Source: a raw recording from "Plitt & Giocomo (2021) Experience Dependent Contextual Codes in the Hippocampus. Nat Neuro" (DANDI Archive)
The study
Head-fixed mice run virtual linear tracks whose appearance is blended between two extremes (morph 0 and 1) while hippocampal CA1 is imaged through an implanted cannula. 'Rare morph' mice trained largely on the extremes, then saw the whole range; 'frequent morph' mice saw all blends equally often. The study asks how prior experience shapes CA1 coding of position and context.

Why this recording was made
One of many sessions; the excerpt was not chosen for its content. Awake female rare morph mouse R4 (CaMKII-cre), two-photon imaging of GCaMP6f in excitatory neurons of the CA1 pyramidal layer; brighter when calcium rises. Left: fluorescence. Right: same field, rise above each pixel's clip median divided by local noise; fine speckle is noise. 140 frames, 0-44.95 s, about 0.32 s apart (5 raw frames averaged, 2x2 binned, aligned, smoothed over neighbouring frames), so fast events are blurred. Constantly bright cells vanish at right. Scale not recorded. Laps (nominal morph): 86 (0.25) to 1.0 s; 87 (0.75) 2.8-12.8 s; 88 (0.5) 14.9-23.9 s; 89 (0.5) 26.0-36.9 s; 90 (0.5) from 38.9 s. Rewards: 9.4, 20.8, 34.3 s. Lick bouts: 8.1-10.4, 20.4-21.6, 31.0-35.1 s.

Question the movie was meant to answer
Which CA1 cells become active, when, and does their activity relate to track position, lap, morph or reward?

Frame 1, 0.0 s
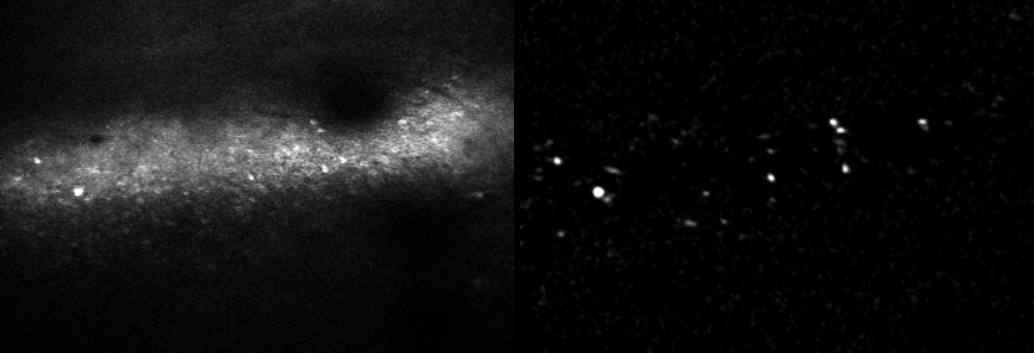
The band crossing the field is the CA1 pyramidal layer, where densely packed excitatory neurons carry GCaMP6f. It lies between darker zones that probably hold mostly dendrites and axons, and the dark patch indenting one edge is probably a blood vessel's shadow. CA1 pyramidal cells combine input from CA3 and entorhinal cortex. In other work, many act as place cells: each fires in a burst over one stretch of track, and calcium enters with the spikes. A change of context can silence them or shift their fields (remapping). Blending two familiar tracks therefore asks whether this mouse, trained mostly on the extremes, treats intermediate scenes as one track or the other, or as something between.

The mouse is now in the last second of lap 86 (morph 0.25), and the layer is sparsely active. About half a dozen scattered cells have calcium well above their own baseline: the strongest toward one end of the layer, and a close pair beside the shadow with another a short way deeper into the band. Most of the band's glow is absent from the rise map, so most cells are near baseline. These cells could be coding the track's end, but spontaneous firing or calcium lingering from earlier spikes would look the same; only repeated laps can separate these.

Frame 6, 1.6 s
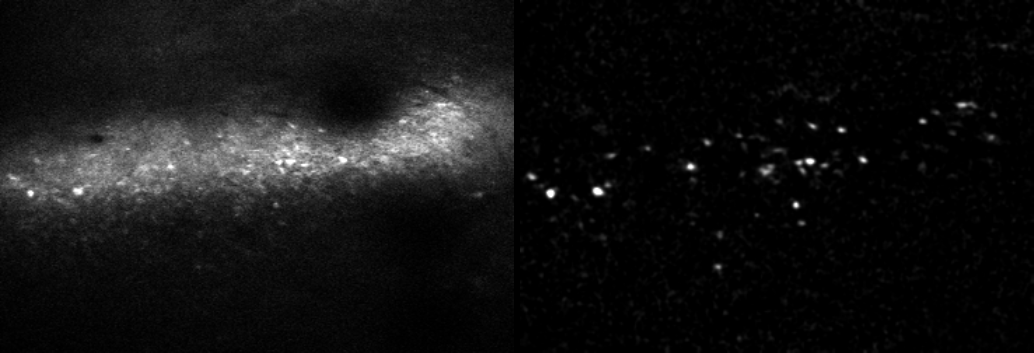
The active set of CA1 neurons turns over as lap 86 ends, and more cells join than drop out. The cell deeper than the close pair and another mid-layer cell lose their calcium signal by about 1.3 s, and the pair fades one member after the other. Loss over roughly a second fits spiking that has stopped, with GCaMP6f following the calcium down. New cells rise one after another: one near the pair by 0.6 s, a mid-layer cell from about 1.0 s, a deeper one by 1.3 s, and one near the strongest cell, bright at 1.6 s. The strongest cell stays elevated throughout, probably because it keeps firing.

Staggered onsets suggest a sequence more than one synchronous burst, though smoothing limits that reading. Some recruitment precedes the lap's end at 1.0 s, so leaving the track cannot be its only trigger. The later cells may code the track's end or the between-lap period; later laps can test this. The faint streaks could be slight tissue movement.

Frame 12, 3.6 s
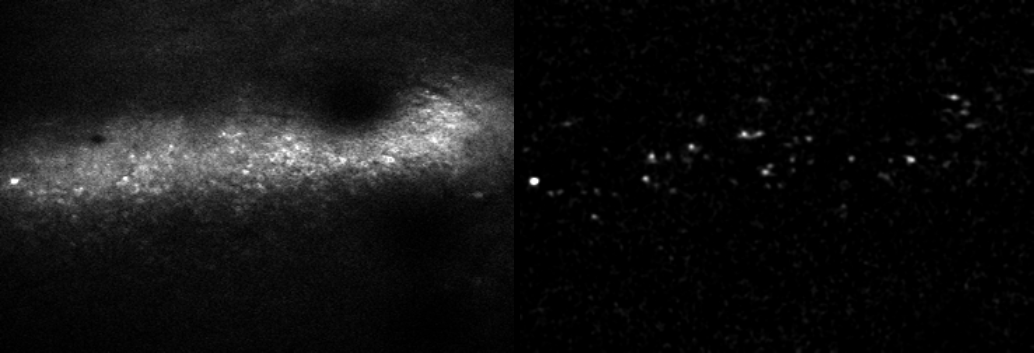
CA1 hands activity from one set of neurons to another as the mouse passes from the gap between laps into lap 87 (morph 0.75, from 2.8 s). Two touching spots in mid-layer, probably neighbouring cells, brighten together by 1.9 s, peak around 2.3-2.6 s and have mostly faded by 3.6 s, so their activity rises and peaks inside the gap. The two bright cells toward one end of the layer, including the one elevated since the start, dim from about 2.6 s and are nearly gone by 3.6 s, as expected if their spiking stopped near the lap's start.

Other cells replace them. A small group between those two sets appears by 2.6 s, and a cell at the extreme end of the layer emerges around 3.2 s and is strongest at 3.6 s. The earlier recruits precede lap onset slightly, though smoothing could advance them. The end cell is a candidate for a field near the track's start, but one traversal cannot separate position from morph or running.

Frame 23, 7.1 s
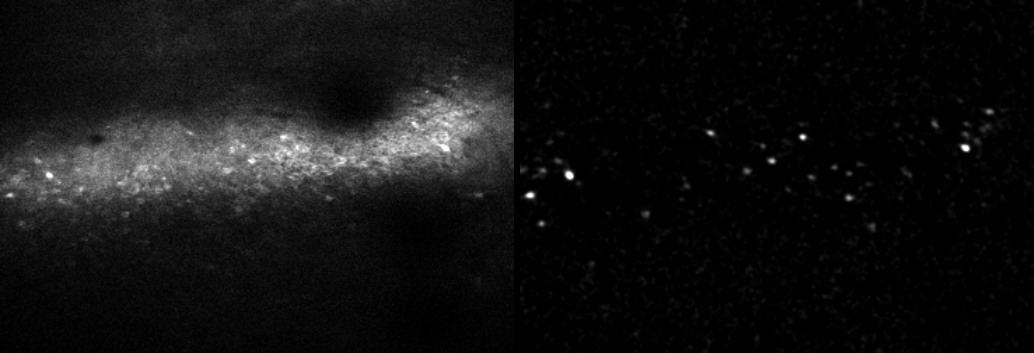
CA1 passes activity through a succession of small cell sets as lap 87 continues, as place-cell coding would predict. The extreme-end cell loses its calcium signal between 3.6 and 4.9 s, so its candidate early-track field was brief. As it fades, a deeper cell nearby rises from 4.2 s, is strong at 4.9-5.2 s and is nearly gone by 5.8 s. A mid-layer cell and another near the layer's edge beyond the vessel shadow share roughly that window.

A shallower cell near the first two emerges at 5.2 s and stays strong from 5.8 to 7.1 s, probably through continued firing; its neighbour flares around 5.8 s and fades. By 7.1 s new cells are bright, including one at the extreme end, distinct from the earlier cell, and one beyond the shadow.

Close neighbours thus peak at different times, matching the weak anatomical ordering of place fields reported elsewhere. This turnover precedes licking and reward, so neither event triggers it, though anticipation, elapsed time or running could contribute.

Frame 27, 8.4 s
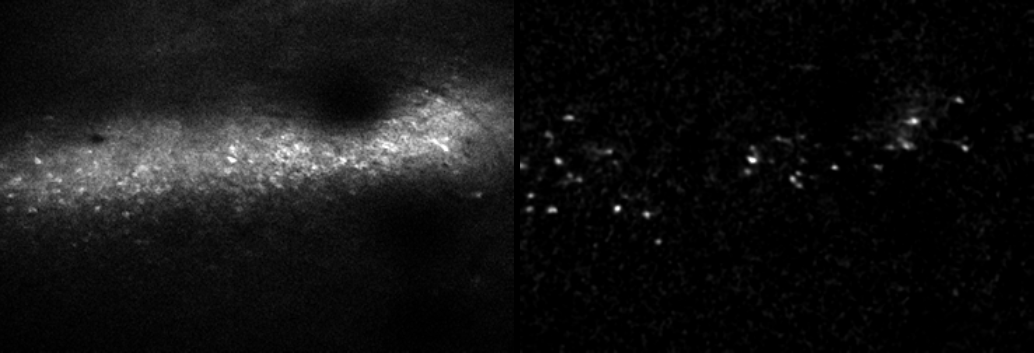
CA1 replaces most of its active set just as the mouse starts licking at 8.1 s, more than a second before reward, so the new pattern belongs to approach rather than delivery. The strong cells at the extreme end and mid-layer lose most of their calcium signal between 7.4 and 8.1 s, while the bright cell beyond the vessel shadow dims mainly by 8.4 s. A deep cell brightens around 7.4-7.8 s, then fades as its neighbour strengthens, another staggered handover. A mid-layer cell emerging at 8.1 s is among the brightest by 8.4 s.

Several of these rises begin by 7.8 s, so licking probably did not trigger them, though smoothing blurs the order. The cells could code position near the reward site, reward anticipation or slowing.

Beside the shadow, a compact bright cell sits within a diffuse, streaky rise. That haze may be neuropil or out-of-focus activity, but tissue movement could also produce it, so it is weak evidence for a synchronous local group.

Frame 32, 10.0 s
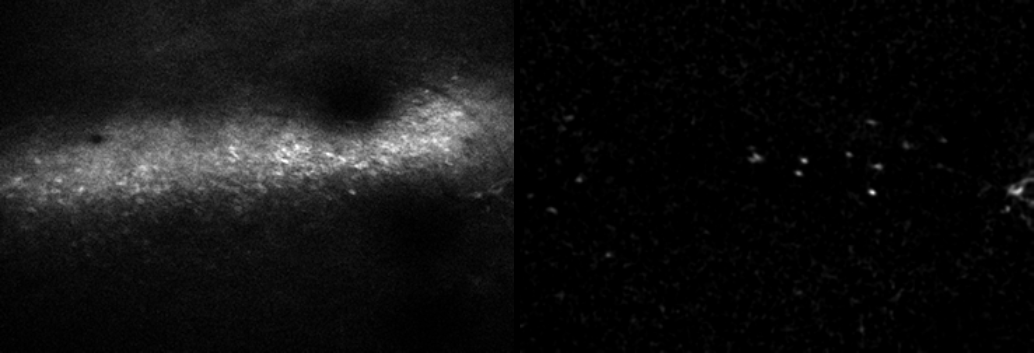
CA1 is narrowing its approach-related activity as the mouse, now almost stopped, reaches reward (9.4 s), and most of the turnover starts before delivery. The deep cells toward the opposite end of the layer from the vessel shadow lose calcium from 9.1 s. A cell beyond the shadow flares at 9.1-9.4 s, then fades. A deep cell near the shadow appears faintly at 8.7 s and strengthens through 9.7 s, and a mid-layer pair persists. This fits coding of the reward zone, though slowing or licking could contribute. Speckle also dims by 10.0 s, so the late fading may be overstated.

The haze beside the shadow stays strong from 8.4 to 9.4 s and then collapses within about 0.6 s. While it lasts, the two ends of the layer lie slightly closer together, each by roughly a tenth of a cell's width. Tissue movement as the mouse brakes therefore probably produces much of it, though neuropil or out-of-focus calcium could add to it.

A branched structure brightens at the field's edge by 9.7 s and strongly by 10.0 s, probably a soma with calcium-filled dendrites. It follows reward closely, but one event cannot establish a reward response; its shape alone cannot exclude a glial cell.

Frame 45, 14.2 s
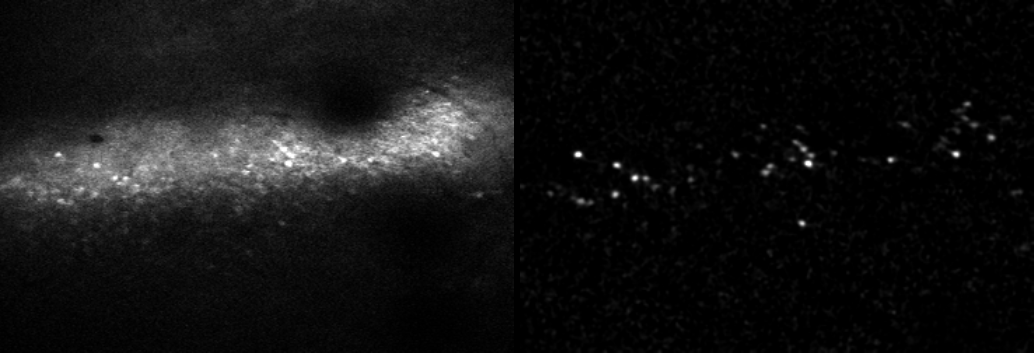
CA1 recruits a broader set of cells after licking stops at 10.4 s, and the expansion precedes the end of lap 87 (12.8 s). Only a few cells hold raised calcium at 10.7 s, but many are active by 12.3 s. Near the vessel shadow, activity passes from the deep cell, strong at 10.7 s, to a shallower neighbour at 11.3 s. By 12.3 s it has reached two more cells, one shallower still and one lying between the first two, so the handovers are staggered without simply sweeping through the layer's depth. The mouse is running again, from a mean of 13 cm/s around reward to 41 cm/s over 10-12 s, so locomotion or final-track position could drive this.

In the gap, a cell toward the opposite end is visible by 12.9 s and strong at 13.6 s; several neighbours join by 14.2 s. They are candidates for coding the gap or anticipating the next lap.

The branched cell's processes fade by 11.3 s while its soma stays bright, then declines slowly. Faster calcium clearance from thin dendrites would explain this, strengthening the neuron reading; the slow tail suggests a large calcium load or some continued firing.

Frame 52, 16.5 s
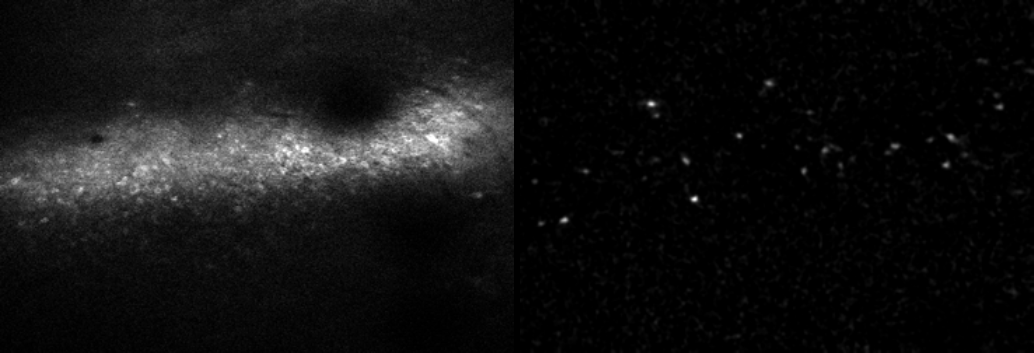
CA1 clears its gap-period activity and starts a sparser sequence as lap 88 (morph 0.5) begins at 14.9 s. Most cells that filled the gap, toward the layer's far end and near the vessel shadow, hold calcium through 14.6 s, weaken unevenly by 14.9 s and are largely gone by 15.5 s. That drop at lap onset resembles the one at lap 87, which strengthens the case for gap-related coding.

A cell at the layer's extreme end is strong at 15.5-15.8 s, then fades as a deeper cell nearby rises from 16.2 s. Position, order and delay after onset match lap 87's early handover. If these are the same cells, their fields survive the change in morph, although elapsed time or running could also align them.

Beyond the shadow, cells rise by 15.8 s and persist. Other recruits follow: a deep cell from 16.2 s and one at the layer's shallow margin, strongest at 16.5 s.

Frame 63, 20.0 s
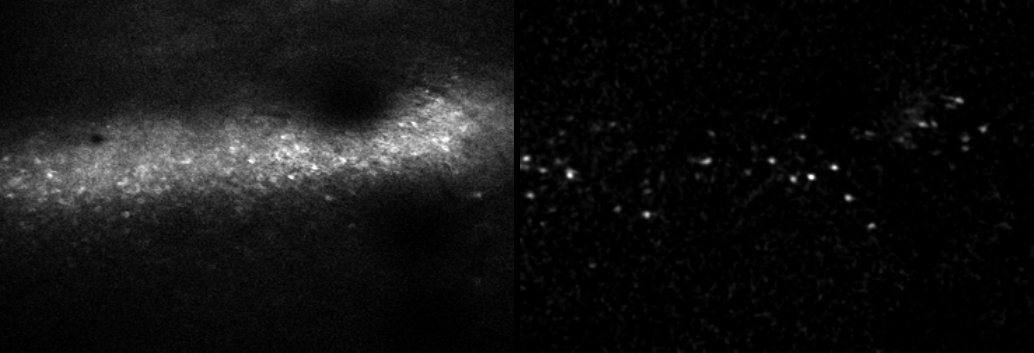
CA1 carries its sequence through the middle of lap 88 and shifts to a new set before licking (20.4 s) or reward (20.8 s). The shallow-margin cell fades by 17.8 s, while a cell outside the layer beyond the vessel shadow flares at 17.1-17.8 s and then declines. Two cells near the layer's far end are strong by 17.8 s; the outermost loses most of its calcium by 18.8 s, but its neighbour stays bright to 19.4 s. Beyond the shadow, another cell peaks at 18.1-18.8 s, then fades. All but the shallow-margin cell were strong at the same sites and nearly the same track positions in lap 87 (the outside-layer cell near 145-150 cm both times), so these fields survive the change from morph 0.75 to 0.5.

A faint branched structure, distinct from lap 87's, lights up at the field's edge at 18.1-18.8 s, before any reward.

By 20.0 s several mid-layer and deep cells are active, some already rising at 19.4 s, and the diffuse haze beside the shadow returns. In both laps it starts shortly before licking, so licking does not trigger it. The layer's two ends again draw slightly together, so tissue movement as the mouse slows is its likeliest source.

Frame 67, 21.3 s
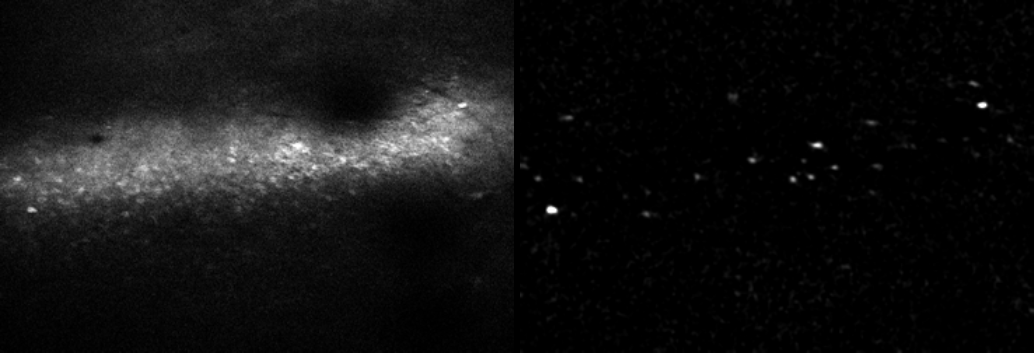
CA1 hands over from approach-related cells to a small, intense set around reward (20.8 s). Three closely spaced mid-layer cells stay strong from before licking through 20.7 s, then weaken together by 21.3 s. Meanwhile, a deep cell near the layer's far end and a cell beyond the vessel shadow emerge by 20.7 s, just before delivery, and stay bright to 21.3 s; a mid-layer cell strengthens alongside them. Reward therefore cannot have started these rises, though it could prolong them. Reward-zone position, licking or slowing remain possible. The deep far-end cell was also active around reward in lap 87. The cell beyond the shadow was silent there and is not the one that flared near reward in that lap, so part of the reward-zone set changes between laps.

The haze peaks around 20.4-20.7 s and vanishes by 21.3 s as speckle falls across the field. It collapsed just as fast after reward in lap 87, and each time the layer relaxes back toward its usual shape, which supports tissue movement.

The branched cell has not reappeared 0.5 s after reward, a delay by which it was visible in lap 87, so a consistent reward response looks less likely.

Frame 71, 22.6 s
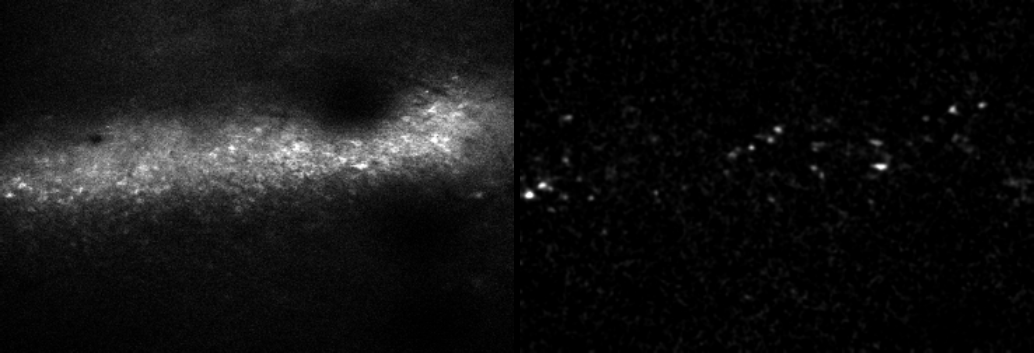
CA1 retires its reward-zone cells and starts a new set soon after licking ends (21.6 s), as it did after reward in lap 87. The deep cell near the layer's far end stays bright to 21.7 s, then loses most of its calcium by 22.3 s. The cell beyond the vessel shadow holds until 22.0 s and is faint by 22.6 s, so spiking probably stopped at different times in the two cells.

Before those signals are gone, a cell at the extreme far end and a cell deep in the layer near the shadow rise by 22.0 s and strengthen. A neighbour of the far-end cell, a short mid-layer row and another cell beyond the shadow follow by 22.6 s. The cell near the shadow occupies the site that peaked about 1.9 s after reward in lap 87 and now peaks about 1.5 s after it. The deeper neighbour that was strong around reward in that lap gives only a weak, brief rise near 22.0 s. A field just past the reward zone is plausible for the stronger cell, though resumed running could produce the same timing.

Only a faint glow appears at or beside the branched cell's site by 22.6 s, 1.8 s after reward, further weakening a consistent reward response.

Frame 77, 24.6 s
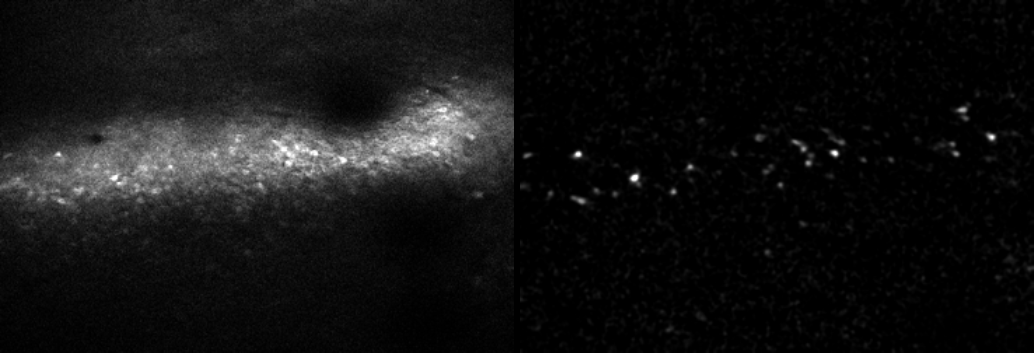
CA1 ends lap 88 (23.9 s) by retiring its post-reward cells and recruiting a set that builds into the gap. The far-end pair holds calcium to 23.3 s and is almost gone by 23.9 s, so its spiking probably stopped before the lap ended. Near the vessel shadow, the first cell weakens from 23.0 s while two neighbours brighten, one shallower and one deeper, lasting to 23.6 s. The same three sites fired in the same order in lap 87 at a similar delay after reward. This supports successive fields on the final track, but the order is not a simple deep-to-shallow sweep.

Toward the far end, one cell is faint at 23.6 s, peaks around 23.9-24.3 s, then declines. A neighbour appears at 23.9 s and stays strong through 24.6 s, when a shallower cell joins; mid-layer cells near the shadow and others beyond it also strengthen. These far-end sites were also active around the previous gap, favouring coding of the lap's end or gap.

At or beside the branched cell's site, a diffuse glow peaks around 23.0-23.3 s and fades by 24.3 s, far weaker and later after reward than the lap 87 flare. A cell well outside the layer flashes at 23.3-23.6 s, as it did faintly near the end of lap 86.

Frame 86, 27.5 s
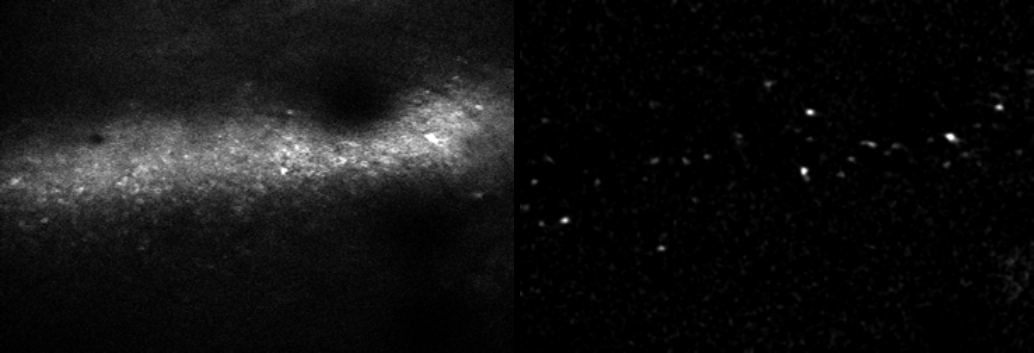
CA1 fills the gap with a broad active set, then swaps it for a sparse sequence as lap 89 (morph 0.5) begins at 26.0 s. One strong far-end cell loses its calcium signal by 25.2 s as many others rise; its neighbour holds through 25.9 s. By 26.5 s most are near baseline, though one mid-layer cell fades only by 27.2 s. This third drop around lap onset strengthens the case for gap-related coding.

The extreme-end cell is bright at 26.5 s and fades as a deeper cell strengthens by 27.5 s, repeating the early handover of laps 87 and 88 at the same sites. A cell beyond the vessel shadow rises by 27.2 s, as in lap 88. A shallow-margin cell rises with it at a site that was silent in lap 88 but active at the same stretch of lap 87, so single cells can drop out of a lap while the sequence persists. Early-track fields stable from morph 0.75 to 0.5 would explain most of this, though matched running could too.

Another branched structure, well away from lap 87's, lights up at the field's edge from 25.2 to 25.9 s, in the gap. Different cells outside the layer therefore flare at different times, and this one says nothing about the earlier cell's relation to reward.

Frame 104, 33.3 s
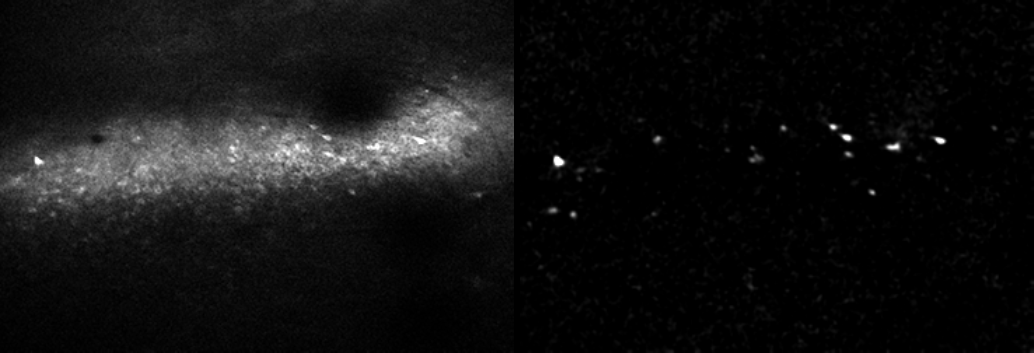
CA1 again steps through small cell sets as lap 89 proceeds, then departs from lap 88's pattern as the mouse slows. Lap 88's shallow-margin cell and the cell outside the layer beyond the vessel shadow flare together, peaking near 28.5 s, and the sustained far-end cell is strong from 28.8 to 30.7 s. Delays and track positions match lap 88, supporting stable fields at morph 0.5. The far-end cell's companion differs: the outer neighbour of laps 87 and 88 barely responds, and an adjacent cell flares at 29.4-30.1 s instead.

Activity then spreads along the mid-layer toward the shadow, starting before licking (31.0 s). The haze appears around 31.0-31.4 s, near 290-305 cm as before, and thins by 33.3 s while the mouse creeps forward at a mean of 13 cm/s. The layer's ends draw together again, so movement linked to slowing fits.

By 33.3 s, another far-end cell and a pair beside the shadow dominate, a second before reward, so delivery did not trigger them. The pair was silent in laps 87 and 88. Population activity resembles lap 88's at the same positions until about 32 s (correlation 0.6-0.9) but not at 33.3 s (0.14). The long, slow visit could recruit these cells, or the ambiguous morph could have shifted part of the map.

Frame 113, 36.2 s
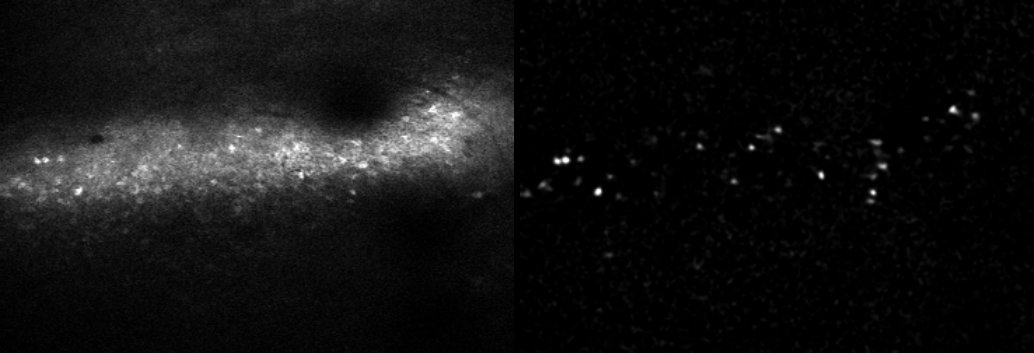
CA1 swaps its approach cells for another set, and the swap again straddles reward (34.3 s) instead of following it. Near the vessel shadow, the upper pair dims by 34.3 s as a cell just deeper strengthens. A deep cell below them, faint at 33.3 s, is strong from 33.6 to 35.9 s, weakening by 36.2 s as several neighbours appear. At the same site in lap 87 the rise also began before reward, while in lap 88 it was only weak. A fixed post-reward delay is therefore unlikely, and reward-zone position or slow running fits better.

One far-end cell holds calcium through reward and dims only around 35.6 s, when a deeper neighbour is strong, at the site that was brightest near the end of lap 86; by 36.2 s a close pair lies at or beside the first cell's site. Most of the set active before 36 s is weak or absent at these positions in lap 88, yet by 36.2 s cells of lap 88's final track reappear. That resembles a brief change of ensemble, though the mouse also lingers here far longer than in lap 88.

The haze is strongest at 34.3-34.6 s and gone by about 35 s, shortly after reward as in both earlier laps, although licking continues. The layer relaxes back with it, so movement during the slow approach remains the best explanation.

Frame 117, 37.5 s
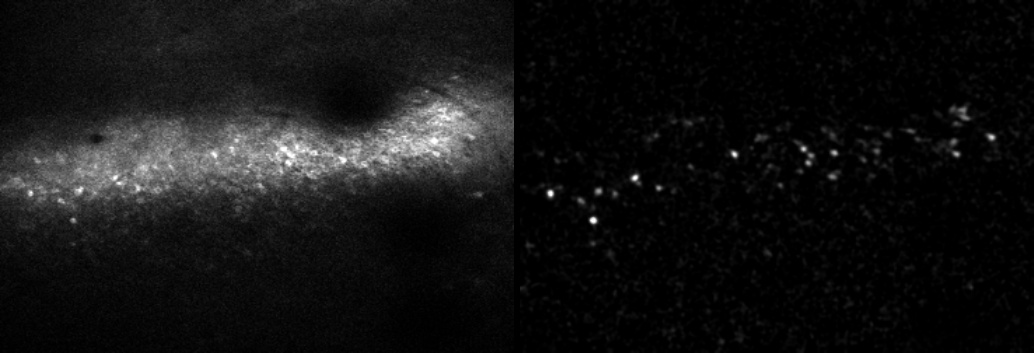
CA1 closes lap 89 (36.9 s) by retiring its post-reward cells and recruiting a gap set in staggered steps, as at the end of lap 88. The far-end close pair loses calcium from 36.5 s and is almost gone by 37.2 s, so its spiking probably stopped before the lap ended. Near the vessel shadow, the deepest cells fade first, but of those still active until 36.9 s one lies deep and two shallow. The three sites active late in laps 87 and 88 recur here, two of them peaking together, so they repeat a timing and not a sweep in depth. The strong cell beyond the shadow, also active late in laps 87 and 88, drops by 37.2 s.

Toward the far end, one cell appears at 36.9 s and declines by 37.5 s, as a neighbour, a deeper cell and an extreme-end cell strengthen. Many weaker mid-layer cells also rise. This timing repeats the previous lap's end despite a later reward, favouring coding of the track's end or gap over delay from reward; matched running remains possible.

A cell well outside the layer, probably a displaced neuron, flares around 36.5-36.9 s. The same site rose near the end of laps 86, 87 and 88, more weakly, so it probably has a field at the track's end, at morphs from 0.25 to 0.75.

